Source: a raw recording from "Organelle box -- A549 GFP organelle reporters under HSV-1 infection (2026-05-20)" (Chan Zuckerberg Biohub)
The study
Live A549 human lung adenocarcinoma cells, each well carrying one GFP-tagged organelle marker, are left uninfected or infected with mCherry-tagged herpes simplex virus 1 at MOI 3 and imaged on a spinning-disk confocal every 3 h.

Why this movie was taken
It is one field of the uninfected control well A2, one of 9 control fields with this marker, for comparison with 16 infected fields in well B2. It was not chosen for what it shows and may be uneventful. Four panels of one field: top left, GFP-tagged GOLGA2 (Golgi apparatus marker), maximum projection that may not span the whole cell depth; top right, label-free phase, one plane; bottom left, the virus's mCherry channel, one plane; bottom right, Hoechst (DNA), one plane. 0.349 µm per pixel. Eight frames, at 0 to 21 h after virus was added to the infected wells; no virus was added here. Cells can move, divide or detach unseen between frames. Contrast is fixed, with gamma 0.7 for fluorescence; the brightest parts can saturate. Bleaching, drift and focus are not corrected. Fields of one well may overlap and are not independent replicates.

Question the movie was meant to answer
Without infection, do the GOLGA2 signal, the nuclei, and cell shape and number change over 21 h, and how?

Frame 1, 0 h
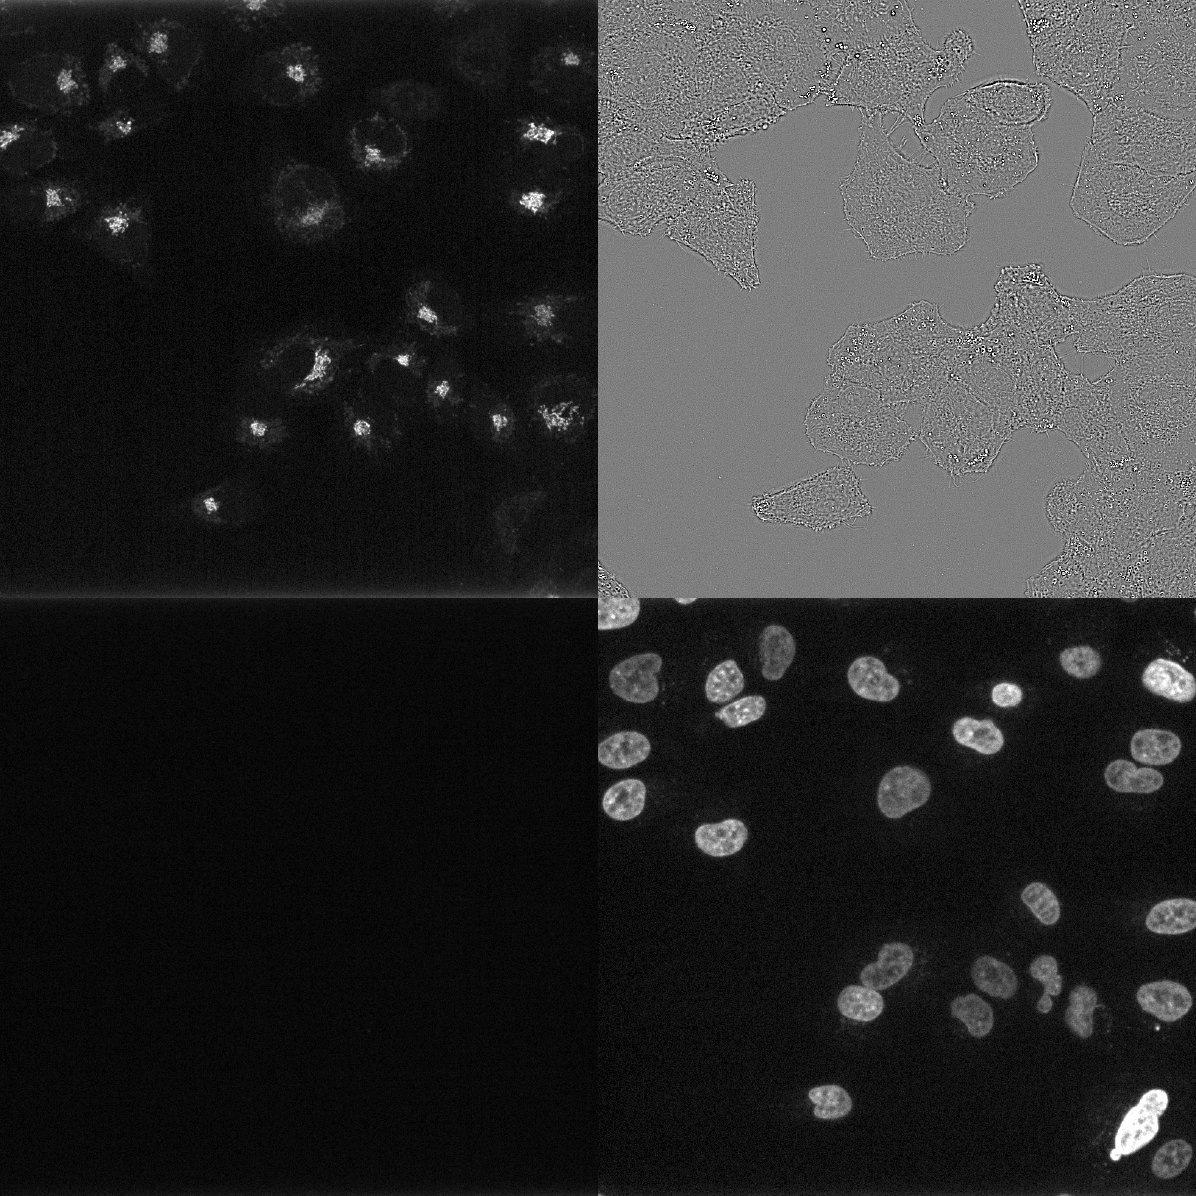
These A549 cells, a line derived from lung adenocarcinoma, grow as flat epithelial islands with bare substrate between them, so they have room to spread, migrate and divide. GOLGA2 (GM130) is a matrix protein on the cis-Golgi that helps tether incoming vesicles and link stacks into a ribbon. In interphase mammalian cells, dynein normally gathers that ribbon near the centrosome, and the ribbon breaks up and reforms at each division. HSV-1 is known to disperse the Golgi, so this uninfected well shows how much Golgi, nuclear and cell-number change occurs without virus.

At 0 h most cells hold a compact GOLGA2 cluster beside the nucleus, as expected of an intact interphase Golgi, while a few have looser or arc-shaped ribbons along the nuclear edge. Some cells carry only faint, diffuse marker, probably reflecting uneven expression. Most nuclei have smooth outlines and textured interphase chromatin, and no clear mitotic figure is visible. Several are indented or lobed, as is common in aneuploid cancer lines. One rounded cell over its neighbour's edge has a small, bright nucleus and little Golgi signal; it may be loosely attached or dying. Another nucleus is blebbed and saturated with Hoechst, perhaps from abnormal DNA content or condensation. The virus channel is empty, as it should be.

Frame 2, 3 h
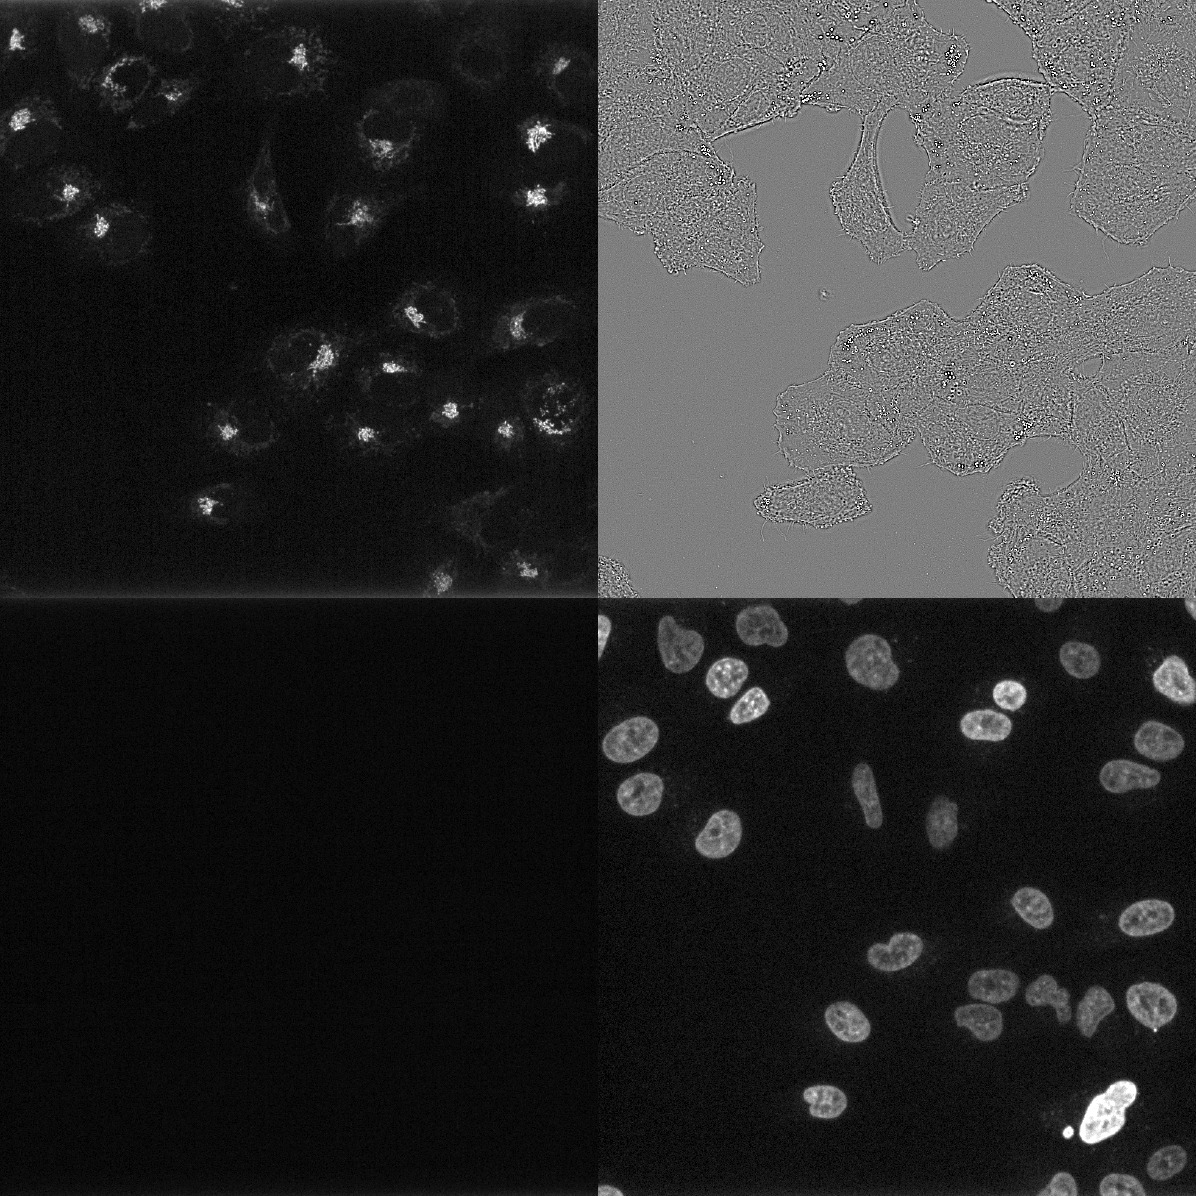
The large cell hanging below the upper island has most likely divided. Its single big nucleus and broad ribbon are replaced by two narrower cells side by side, each with a smaller nucleus and its own GOLGA2 cluster. The Golgi disassembles in mitosis, so both daughters had probably rebuilt theirs within this 3 h gap, although the division itself went unseen.

The islands also spread into bare substrate, most clearly at lower right. At the left end of the central island, one cell's Golgi now lies on the side of its nucleus facing the advancing edge, as polarised migrating cells often arrange it. Most Golgi stay compact, but one interphase cell at right now has GOLGA2 in scattered spots around its nucleus, so dispersal alone does not identify infection.

The rounded cell looks flatter with a smooth, intact nucleus, which weakens the earlier suggestion that it was dying. Near the saturated nucleus lies a separate Hoechst-bright body, perhaps its former bleb.

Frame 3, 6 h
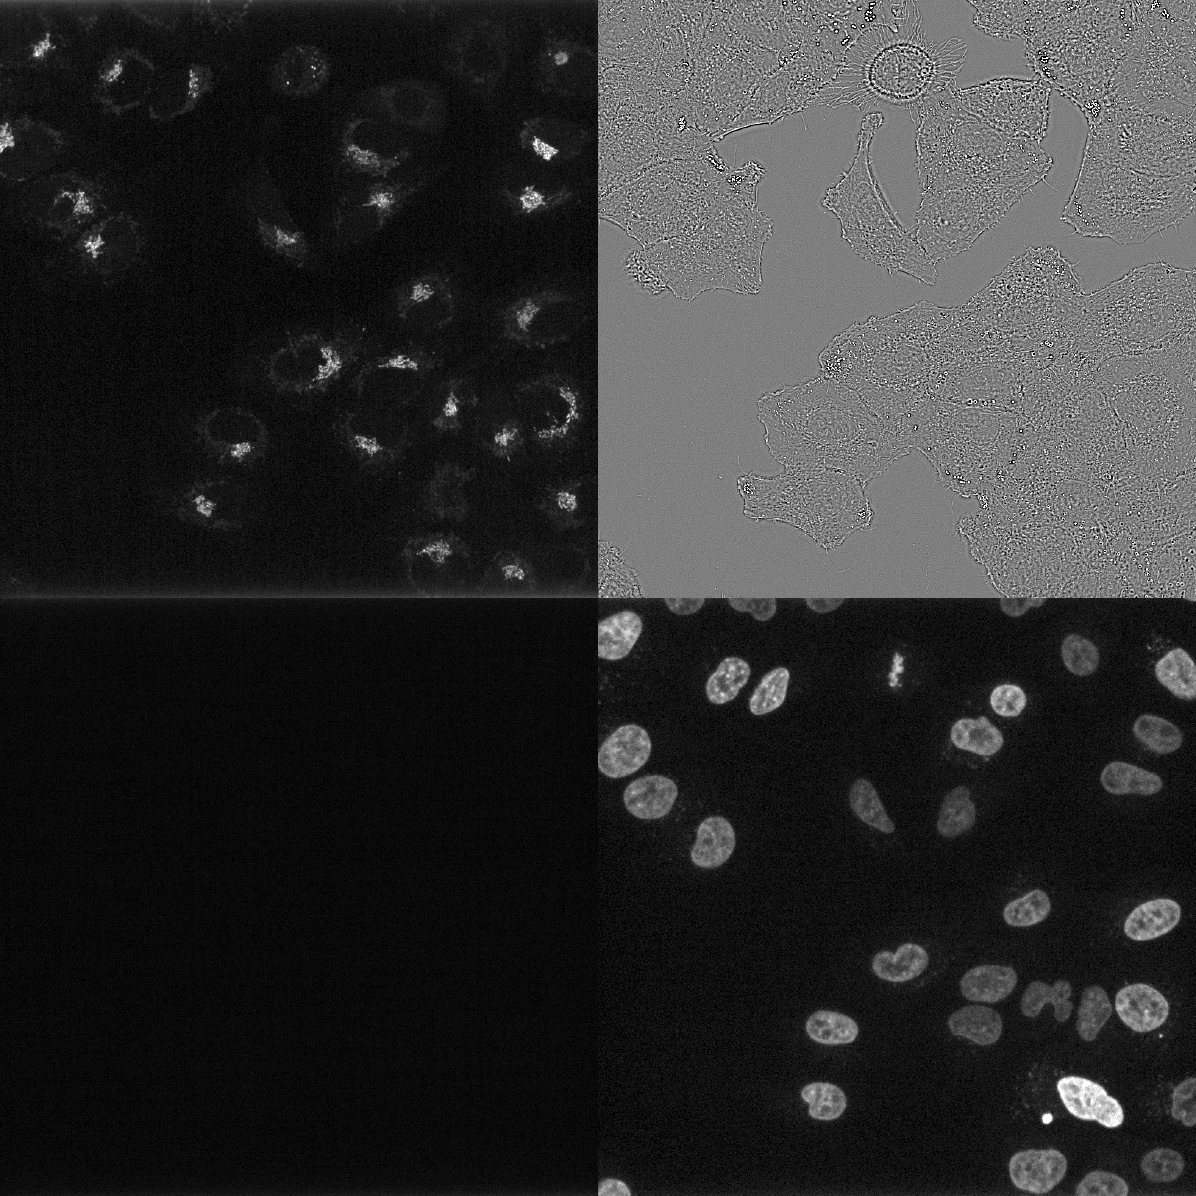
A cell in the upper island has entered mitosis. Its large interphase nucleus has become a narrow, slightly ragged bar of condensed chromosomes, a metaphase or late prometaphase plate seen edge-on. The cell has rounded up, leaving radial retraction fibres that probably mark its former adhesions. Its compact GOLGA2 cluster is now faint haze with a few spots. In other mammalian cells, CDK1 phosphorylation of GOLGA2 helps block p115-mediated vesicle tethering as the Golgi breaks up [PMC6754406], so this is normal mitotic dispersal without virus.

The interphase cell with scattered Golgi at 3 h now carries a more continuous arc beside its nucleus, so that dispersal was at least partly reversible. The cell has kept the same single interphase nucleus since 0 h, when its ribbon was already loose, so this was probably interphase ribbon remodelling and not reassembly after a division.

The islands keep closing gaps: the lower-right notch has filled and the lone cell below now touches its neighbour. The narrow cell between islands has apparently released its tail, and its Golgi sits on the side of the nucleus away from that tail, as in polarised migration.

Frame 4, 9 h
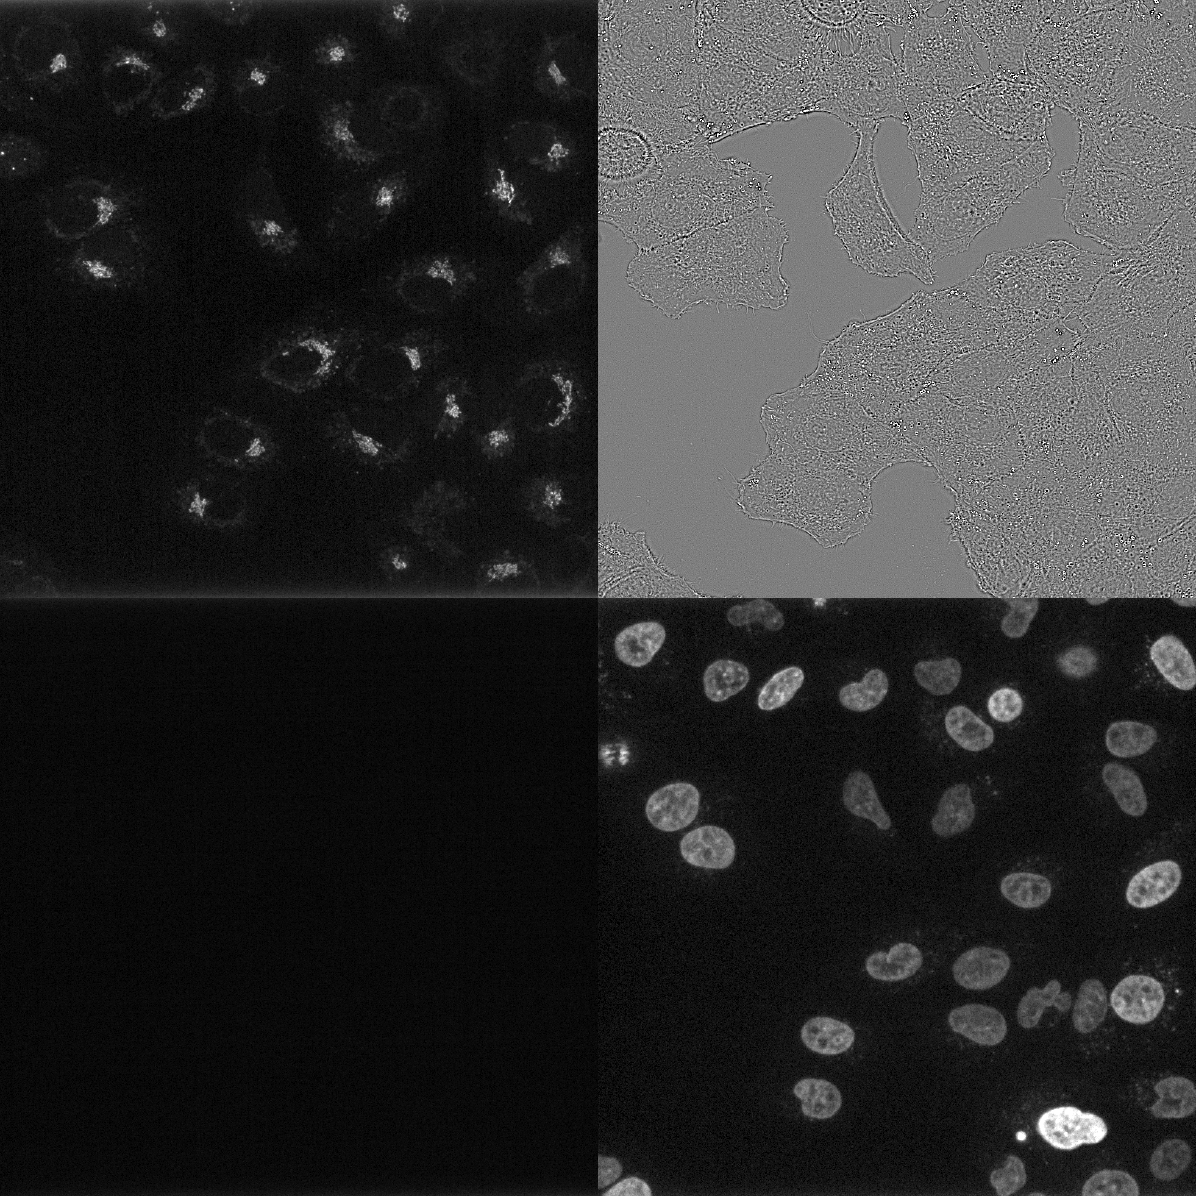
The mitotic cell of the upper island has very probably completed division. Where its metaphase plate lay, two smaller interphase nuclei now sit in flat, respread cells, each with a compact GOLGA2 cluster. Chromosome segregation, nuclear reformation and Golgi reassembly therefore fit within one 3 h gap, supporting the inference made at 3 h.

Division continues elsewhere. At the left edge, a cell with a large nucleus and bright Golgi has rounded up; its Hoechst signal is now two close parallel bands, probably early anaphase, and its GOLGA2 is reduced to faint haze and a few spots. A rounded cell cut by the top border, with condensed DNA and retraction fibres, is probably mitotic too.

The islands are merging as cells spread across gaps. The narrow cell touches the upper island again, so its apparent tail release at 6 h may partly reflect its neighbour rounding up for mitosis. The Hoechst-bright body has moved with the saturated nucleus, suggesting both lie in one cell, perhaps as a micronucleus.

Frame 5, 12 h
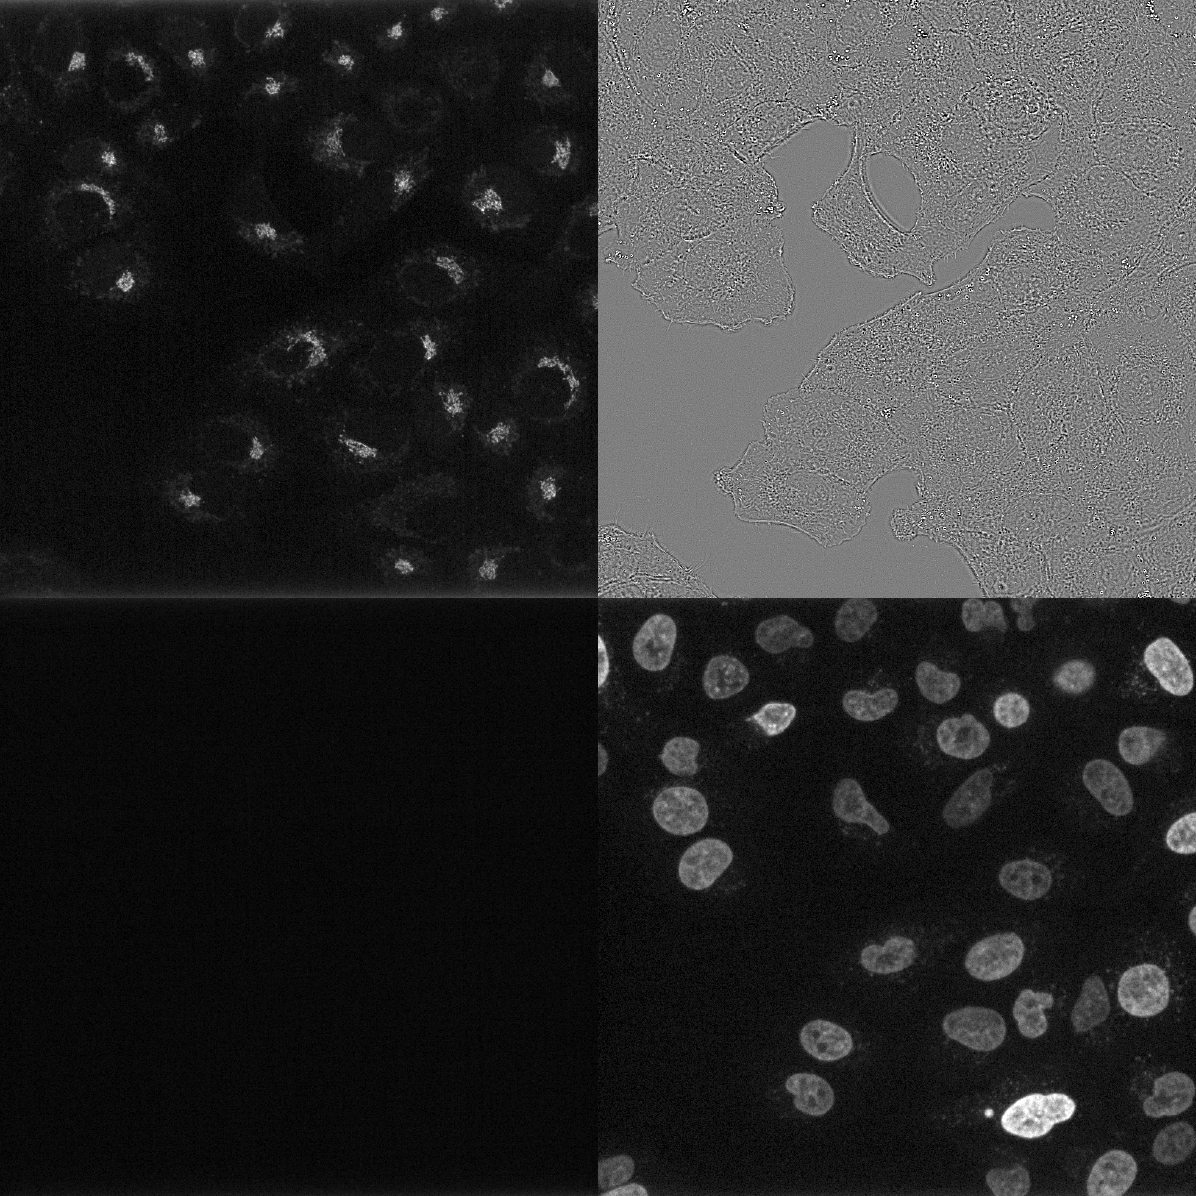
The mitotic cell at the left edge has very probably finished dividing. Two interphase nuclei flank its former position, one of them cut by the border, and the fully visible, respread daughter already has a compact GOLGA2 cluster. This is another Golgi reassembly within 3 h. The rounded cell at the top border has flattened too, and a new interphase nucleus there suggests it also divided. No clear mitotic figure remains.

The islands keep merging: the narrow cell has broadened and, with its neighbour, now encloses an oval patch of bare substrate. Nearby, a smooth oval nucleus has become smaller, brighter and angular with a pointed tip. It may be squeezed or starting to condense before death, though its cell keeps a small, compact Golgi.

The saturated nucleus moved about 12 µm toward the lower notch with its bright body on the leading side, strengthening the micronucleus reading. Its cell still has only diffuse GOLGA2 haze, yet appears motile rather than dying.

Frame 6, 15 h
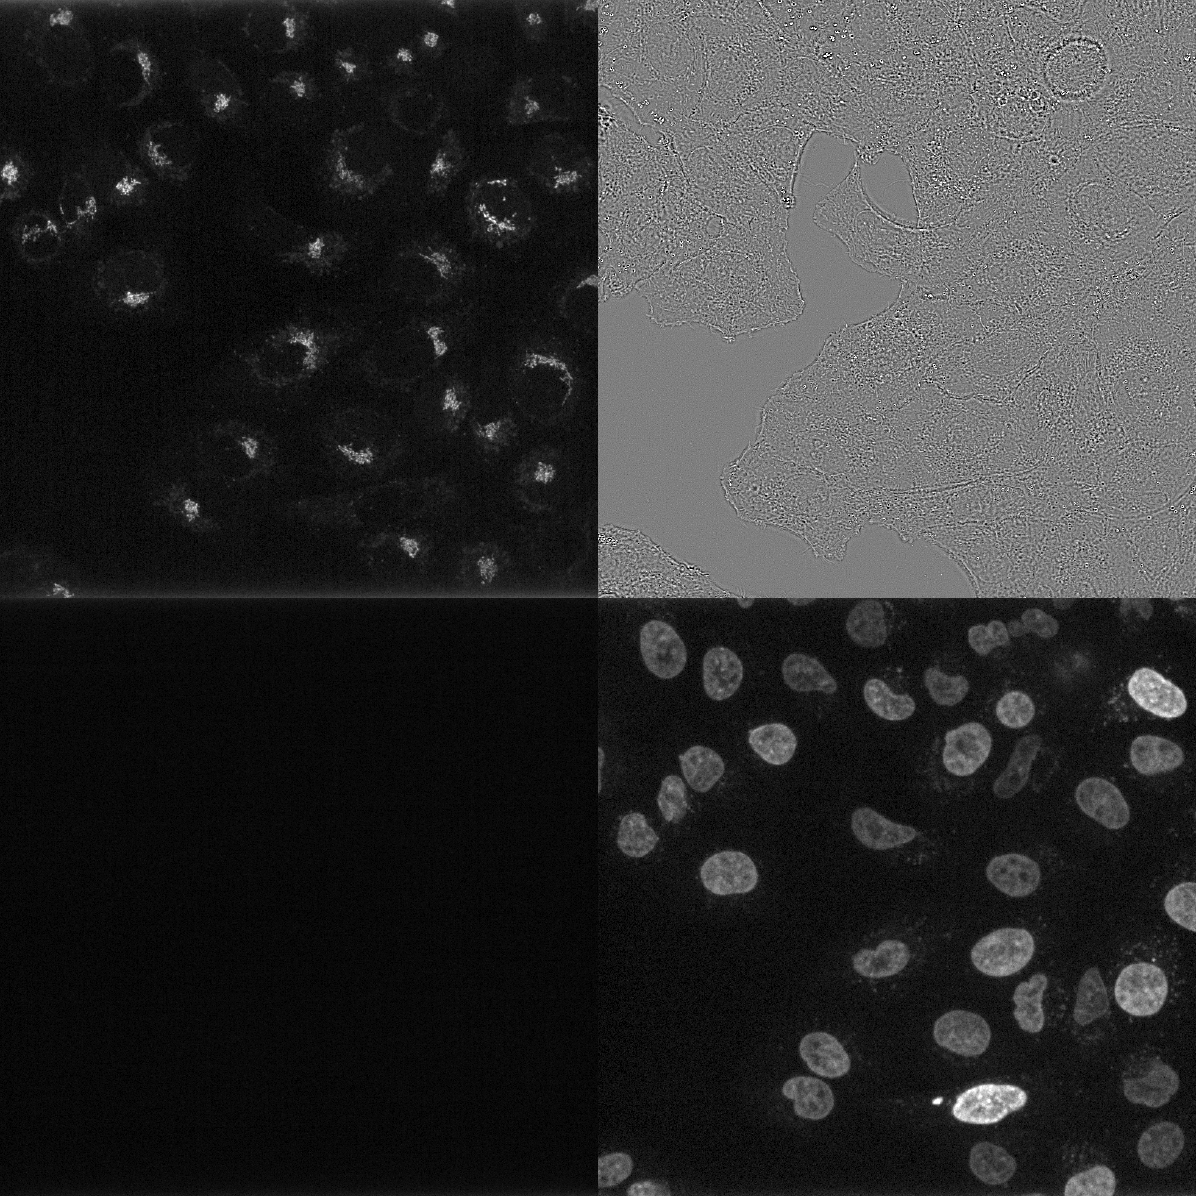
Division continues in the uninfected cells. At the left, the large nucleus that had a broad GOLGA2 arc at 12 h is very probably now two smaller nuclei, each with a little under half its Hoechst signal. Their Golgi are looser, partly encircling ribbons, perhaps because the daughters are still gathering them after mitosis.

Farther right, a cell has spread its large, compact Golgi into bright fragments around a still-intact interphase nucleus. Ribbon unlinking in G2, which other mammalian cells need before mitosis [PMC10941482], could explain this, but entry into mitosis would have to confirm it. Near the top right, another cell has rounded up. It carried only faint, diffuse GOLGA2 even when flat, so its lack of a Golgi cluster is no sign of mitotic dispersal. Its DNA is out of focus, so mitosis and detachment both remain possible.

The angular nucleus has become larger, rounder and dimmer, which favours transient squeezing and argues against the death suggested at 12 h.

The islands have closed the small bay and nearly filled the lower notch. There, the saturated nucleus advanced roughly 17 µm with its bright body ahead of it, again indicating a motile cell.

